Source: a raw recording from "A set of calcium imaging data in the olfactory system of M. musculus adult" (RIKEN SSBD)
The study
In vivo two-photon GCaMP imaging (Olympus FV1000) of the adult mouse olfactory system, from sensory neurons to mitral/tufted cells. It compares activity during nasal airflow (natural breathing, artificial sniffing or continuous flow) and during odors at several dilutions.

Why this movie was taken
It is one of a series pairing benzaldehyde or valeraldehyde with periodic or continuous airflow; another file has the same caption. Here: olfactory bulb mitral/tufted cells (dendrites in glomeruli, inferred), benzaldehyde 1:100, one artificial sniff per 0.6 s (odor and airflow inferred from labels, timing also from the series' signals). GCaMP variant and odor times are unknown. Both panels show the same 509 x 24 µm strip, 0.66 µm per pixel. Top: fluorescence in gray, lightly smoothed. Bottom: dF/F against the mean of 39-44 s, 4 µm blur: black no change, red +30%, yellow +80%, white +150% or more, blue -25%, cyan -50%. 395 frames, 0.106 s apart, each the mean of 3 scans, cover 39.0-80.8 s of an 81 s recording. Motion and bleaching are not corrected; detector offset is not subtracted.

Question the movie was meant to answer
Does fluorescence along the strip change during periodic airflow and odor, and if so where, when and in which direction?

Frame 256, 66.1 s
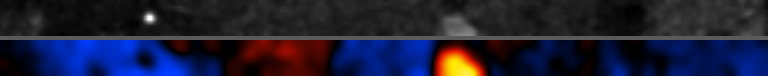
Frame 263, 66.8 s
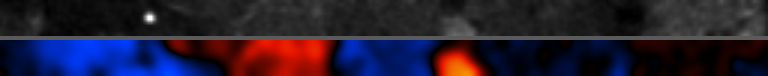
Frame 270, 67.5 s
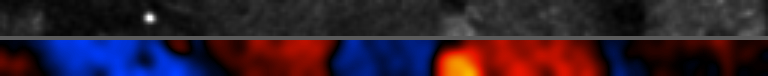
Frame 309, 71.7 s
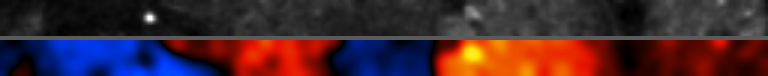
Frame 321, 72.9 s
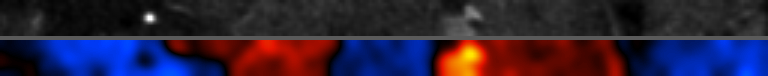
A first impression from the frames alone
A weak odor responder fires a delayed, growing train of ten sniff-spaced bursts, starting about 6.5 s after the last odor pulse elsewhere. Seen: this territory rose only +20-25% at 54.5 s, was quiet and almost without rhythm from about 61 s, then burst from 67.0 to 72.4 s, growing over about six sniffs to a plateau near +135-140%. No other large territory joined. From the notes: a repeat shows the same train and a continuous-airflow companion does not. Inference: an odor offset leaves a slowly maturing gain change that pulsed air reads out, such as fading inhibition, facilitation or recovery from receptor adaptation. An unrecorded second stimulus is not fully excluded, but return of the same odor should have driven the third territory.

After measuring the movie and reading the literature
A quieted smell unit restarts, half a sniff late
In two of two trials in what appears to be one mouse, a unit of the olfactory bulb that had reacted early and briefly to a strong almond-like odor began, about 6.7 seconds after the odor ended, to fire growing bursts on every artificial sniff, nearly half a sniff out of step with its normal rhythm, until the airflow stopped.

What cannot be tested comes first: these movies hold no valve, airflow or odor trace, no sensory-axon or interneuron signal and no other dose. The cause is therefore inferred. The event is not.

In two of two benzaldehyde trials with periodic airflow, one glomerular territory responds briefly at odor onset, loses its rhythm, and about 6.7 s after the odor ends bursts once per 0.6 s sniff. Bursts grow over about six sniffs to roughly 6.5 times the onset response. The trials agree closely: 12.60 and 12.59 s from odor onset to first burst. None of two valeraldehyde-periodic and none of two continuous-flow trials show it.

Three points change the first reading. The train ends because the airflow rhythm ends, at about 72.7 s, so ten is not its natural length. The territory is early rather than insensitive: it precedes the large responder in three of three benzaldehyde movies and follows it in three of three valeraldehyde movies. And the bursts are not an amplified baseline rhythm. Relative to an airflow follower, lag moves from about -100 ms to +171 and +195 ms, nearly half a cycle, with bootstrap intervals of about ±12 ms. The late phase is already there, very small, during odor and in the gap. A left-edge territory shares it weakly.

My leading explanation, about 38%, is a sensitive glomerulus whose input is overdriven and returns as residual odor clears, firing while concentration falls. Silencing by sustained depolarization is known in receptor neurons lacking OMP (PMC7198493). Several measurements speak against it: this territory's fluorescence is not deeply lowered in the gap, unlike its early neighbor; lag does not drift back over ten bursts; and when flow stops for good it goes quiet in both trials. In continuous flow a peak occurs around flow-off, but its ramp begins earlier, and the later rise also follows valeraldehyde. Sniff-locked inhibition with rebound is nearly as likely (about 32%). A faint second stimulus (about 12%) is not excluded, given the exact delay.

Frame averaging cannot have produced the shift, since the reference in the same frames does not move.

The nearest paper I opened, PMC13066794, reports glomeruli active after odor offset. What remains new is the long gap, the growth and the phase shift, in one territory and two trials. The probable source paper could not be read and may plot this trace. Axon imaging across doses, with a photoionization trace and airflow beyond 73 s, would decide: under the leading account, weaker odor shortens the gap and longer airflow restores normal phase.

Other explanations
(1) Bulbar inhibition locked to the sniff, with rebound and a slowly rising gain (the first reader's 'gain change'), about 32%. For: inversion precedes growth; T4's floor is not deeply lowered; T0 shares the phase. Against: PMC8059884 finds that suppression of mitral/tufted cells mostly mirrors the glutamate input. Untested here.
(2) Long-latency response to a faint benzaldehyde tail without block, about 13%. For: only a sensitive glomerulus would respond, and the shift can be read as a delay of about 280 ms. Against: it should shrink and lag more as odor decays, but it grows with fixed lag.
(3) Unlogged second or leaked stimulus at about 67 s, about 12%. For: the two delays agree to 0.01-0.02 s; a faint one could drive T4 alone. Against: T2 shows no onset step; benzaldehyde-continuous is flat at 68-70 s; nothing in valeraldehyde trials. No valve log.
(4) Simple recovery of the baseline airflow rhythm, about 3%. Against: amplitude about 13 times baseline (1.09-1.14 against 0.083-0.085) and opposite phase.
(5) Imaging, averaging or display artefact, under 2%: see tried_and_rejected.

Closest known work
NEAREST, PMC13066794 (opened, passages and 12,000 characters): mouse mitral/tufted glomerular imaging and locust recordings; post-odor OFF ensembles anticorrelated with ON responses and lasting seconds. Same: glomeruli active after offset. LEFT AS NEW: a gap of about 6.7 s, sniff-by-sniff growth, and a shift of nearly half a cycle in sniff phase, none of which appear in the parts I read.
PMC7198493 (opened, passages): olfactory receptor neurons lacking OMP are silenced by sustained depolarization, with delayed recovery. Same: candidate mechanism. Differs: cells with OMP keep firing; not bulb output.
PMC8059884 (opened, passages): glutamate input to mitral/tufted dendrites adapts, facilitates or is suppressed. Differs: described during odor.
PMC4585128 (opened, passages): glomerular habituation after 30 s odor, recovering over minutes, attributed to the periphery. Differs: reduced responses, no late train.
PMC6397952 (opened, passages): mitral/tufted responses to concentration decrements, on the scale of one sniff.
PMC3027679 (opened, passages): artificial nasal flow rate reshapes bulbar odor responses.
PMC3578271 (search abstract only): offset-coding juxtaglomerular cells.

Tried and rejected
Could processing have made it? Each frame averages three scans (0.106 s, about 5.7 frames per sniff), which blurs peaks and limits single-burst timing, but T4 and T5 are read from the same frames and T5's phase does not move, so averaging or aliasing cannot create T4's shift. Unsubtracted offset and the 39-44 s baseline change percentages, not times or phase. Lightly smoothed gray and the 4 um blur cannot bridge T4 and T0, about 300 um apart. The excerpt starts at 39 s and ends at 80.8 s, so earlier stimuli and the later course are unseen. Clipping: none. Drift: borders fixed, neighbors flat.
Rejected statements: 'ten bursts' as an intrinsic count; 'weak responder' as a statement about sensitivity; 'no other territory' (T0); T4 as deeply silenced (its floor is near that of valeraldehyde trials).
Method limit: the odor-period lag of T4 depends on the fit (about +210 ms with detrending; +147 and +120 ms by cycle bootstrap) and T5 itself shifts by about 65-75 ms then, so only its late sign is used. Phases fitted in continuous-flow movies were discarded. The juxtaglomerular cell's post-odor phase disagreed between replicates.

